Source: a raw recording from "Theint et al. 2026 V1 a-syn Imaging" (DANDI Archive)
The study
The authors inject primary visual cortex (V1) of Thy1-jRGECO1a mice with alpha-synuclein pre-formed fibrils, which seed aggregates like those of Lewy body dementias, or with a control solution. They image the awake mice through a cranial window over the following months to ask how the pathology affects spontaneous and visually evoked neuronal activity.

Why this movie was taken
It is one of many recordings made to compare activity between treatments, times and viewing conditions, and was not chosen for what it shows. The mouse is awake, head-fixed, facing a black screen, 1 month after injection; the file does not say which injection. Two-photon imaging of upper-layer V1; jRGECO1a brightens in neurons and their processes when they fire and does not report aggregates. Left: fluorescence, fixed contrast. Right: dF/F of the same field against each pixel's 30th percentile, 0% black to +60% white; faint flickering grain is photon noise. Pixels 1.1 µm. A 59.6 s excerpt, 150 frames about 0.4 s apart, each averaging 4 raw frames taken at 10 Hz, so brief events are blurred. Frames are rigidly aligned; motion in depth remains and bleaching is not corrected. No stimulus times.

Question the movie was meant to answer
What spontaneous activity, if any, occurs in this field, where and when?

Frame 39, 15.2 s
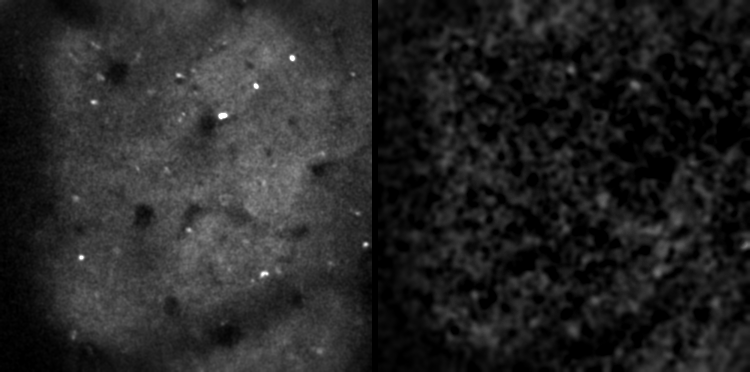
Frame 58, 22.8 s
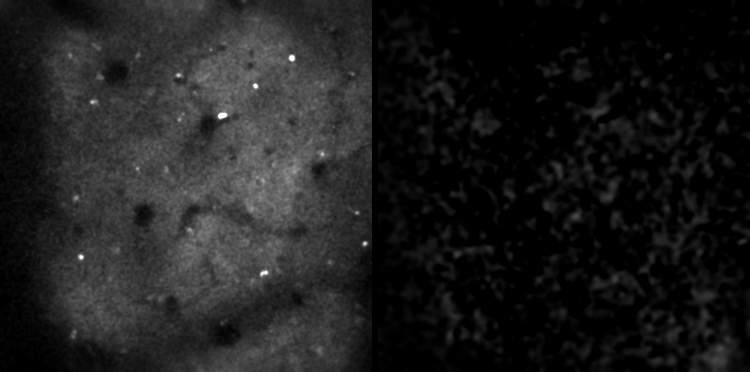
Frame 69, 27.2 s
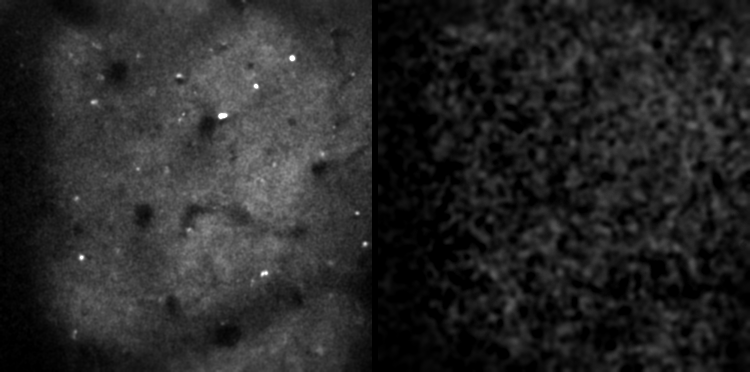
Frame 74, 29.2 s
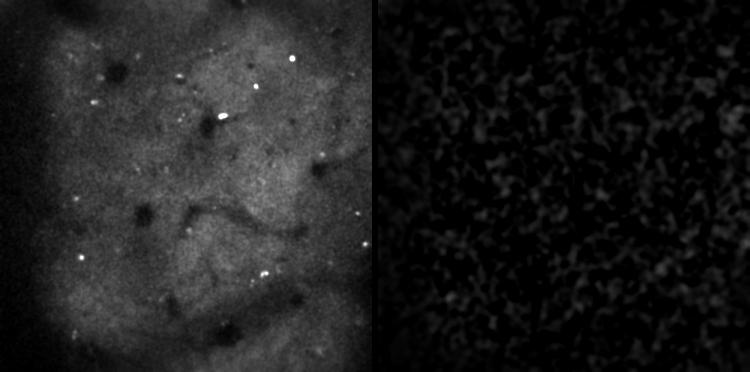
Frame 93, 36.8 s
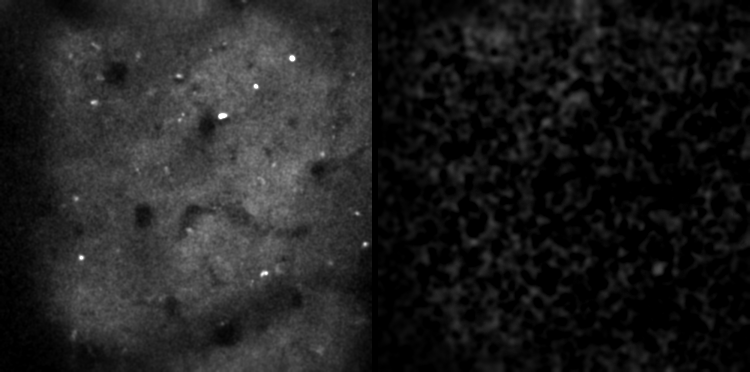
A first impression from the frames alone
The same neuropil patch goes dark between the two waves in both broad episodes. At 11.6 s, and again at 42.4 to 42.8 s, the broad calcium rise does not decay evenly. A patch around the vessel profile left of the central vessel, and the top margin near the dark vessel band there, fall to the floor of dF/F while the left and lower-left neuropil stay above it. The two dark areas overlap closely although about 31 s apart. The notes treat the trough as a uniform return to baseline. One reading (inference) is vascular: arousal-linked dilation of vessels in or above the plane absorbs light or pushes tissue aside after each wave. A second is a repeatable tilt or depth shift, as in a stereotyped body movement. A third is local suppression of input. Only the last is neuronal, and the first two would mean part of the wave shape is not calcium.

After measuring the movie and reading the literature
Two image regions dim between paired activity peaks
In 2 of 2 broad bursts of activity in one recording, the same two regions dimmed between the burst's two peaks while the tissue was deforming; movement fits the dimming at the top edge, but the cause of the dimming in the central patch could not be determined.

Two broad brightenings of V1 neuropil occur in this one-minute movie, each with two peaks. The claim is that the same places go dark between the peaks. In 2 of 2 episodes that is so, but the cause is not established: no depth stack, second channel or raw 10 Hz data was available, and the motion test of the central patch came out negative.

Seen: the darkest areas of the two troughs overlap with Dice 0.58-0.66, against 0.16 for random quiet pairs. In a scan of 196 overlapping windows, tissue just below the left-central vessel profile ranks among the five lowest in both episodes, and the top-left margin within the lowest 16. Troughs resemble each other (0.72) more than they resemble their own second peaks (0.40-0.45). The patch is darker than each flank separately.

The claim needs narrowing. In episode 1 the patch never falls below baseline; in episode 2 it reaches only about -4%. The black-floored display exaggerates it. The margin is not special to troughs: it dips at rest, to -13%. Quiet frame 75 overlaps the episode-2 mask as well as episode 1 does, and the leading quiet brightness pattern resembles both troughs. That partly meets the reader's own refutation condition.

Tissue deforms during both episodes, stretching by about half a percent. At the margin, a model trained on quiet deformation predicts the average trough (-10.9, observed -10.2), with modest held-out power and loose frame-by-frame fit. For the patch the model has no held-out power and underpredicts. In-plane displacement explains at most 1 percentage point anywhere. Deformation is also as large when the patch is bright. Depth movement is therefore an inference: favoured for the margin, only the leading candidate for the patch.

Overlying vessels may absorb light; visible vessels do not dilate consistently, but surface vessels are unseen. Uneven calcium remains possible for the patch, about one in four; something as specific as a repeatable neuronal pattern worth reporting, about 12%.

Processing: averaging four raw frames can blur fast motion, rigid alignment leaves stretch and depth motion, and dF/F with a zero floor and dim baselines exaggerates contrast. These can shape the dips; depth motion left uncorrected could produce them. Excerpting cannot create them but limits the count to two episodes.

None of five other movies showed a consistently repeating pattern, four being testable, and all are weak comparisons. Movement and occlusion artefacts in awake mouse cortex are known (PMC7318612; PMC12119086). The source paper could not be read. What remains is a caution about reading the spatial shape of these events as calcium.

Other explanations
1. Absorption by vessels above the plane (occlusion): about 25% for the margin, 30% for the patch. For: both sites adjoin vessels; the margin falls 12% below baseline; effect documented in awake V1 (PMC12119086). Against: radial diameter of the patch vessel is z 2.3 at frames 30-32 but 0.5 at 106-108, and the four other vessels show no consistent dilation; an area measure rose about 10% there in both episodes but stayed up while the patch was bright; no clear lagged relation to small global rises (at most |0.29|); reversal in 1-2 s seems fast for dilation (established knowledge). Surface vessels untested.
2. Real uneven neuropil calcium (less input, faster decay, or suppression): about 10% for the margin, 25% for the patch. For: in-plane warp and quiet motion model do not explain the patch; it stays above baseline in episode 1, as a locally smaller response would; the dip is darker than both flanks. Against: slight undershoot in episode 2; patch and margin covary at rest; no activity-independent channel.
3. Noise, display or processing alone: about 5%.

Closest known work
Nearest opened: PMC7318612 (passages): axial shifts of microns in awake mouse V1 during locomotion give false two-photon intensity changes. Same: preparation and non-calcium brightness change. Differs: synaptic boutons, depth measured from vessels. Left as new here: only that one spatial pattern recurred in 2 troughs of 1 movie; this is an instance, not a new kind of effect.
PMC12119086 (opened, passages): GFP brightness changes with behaviour and vessel cross-section in mouse cortex. Same: awake V1, activity-independent changes. Differs: GFP, cell ROIs, about 1% population average at locomotion onset; it found brain motion small and of different kinetics from its GFP signals, which favours occlusion over motion in that preparation.
PMC6181368 (opened, passages): Thy1-jRGECO1a accumulates in lysosomes; relevant only to bright puncta.
PMC8802326 (not opened, abstract): fidgeting drives neural and haemodynamic signals.

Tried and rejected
In-plane displacement as the main cause: rejected (warp predicts at most 1 point). Motion model for the central patch: no held-out power; my earlier fitted values for it (R2 0.22) were in-sample. In-plane vessel dilation: not reproduced in episode 2. Puncta contrast as evidence of defocus: withdrawn as evidence; across 46 puncta the median is -8.8% at frame 30 and -10.4% at 107, but -5.4% at 29, +1.9% at 108, -10.7% at non-trough frame 40, and the quiet minimum is -9.3%. Per-punctum values too noisy. Structural map match between troughs (r = 0.30) is not trough-specific, since adjacent episode frames match nearly as well. Fixed-lag dimming after small rises: weak. A check failed on a library argument and was redone as a check.

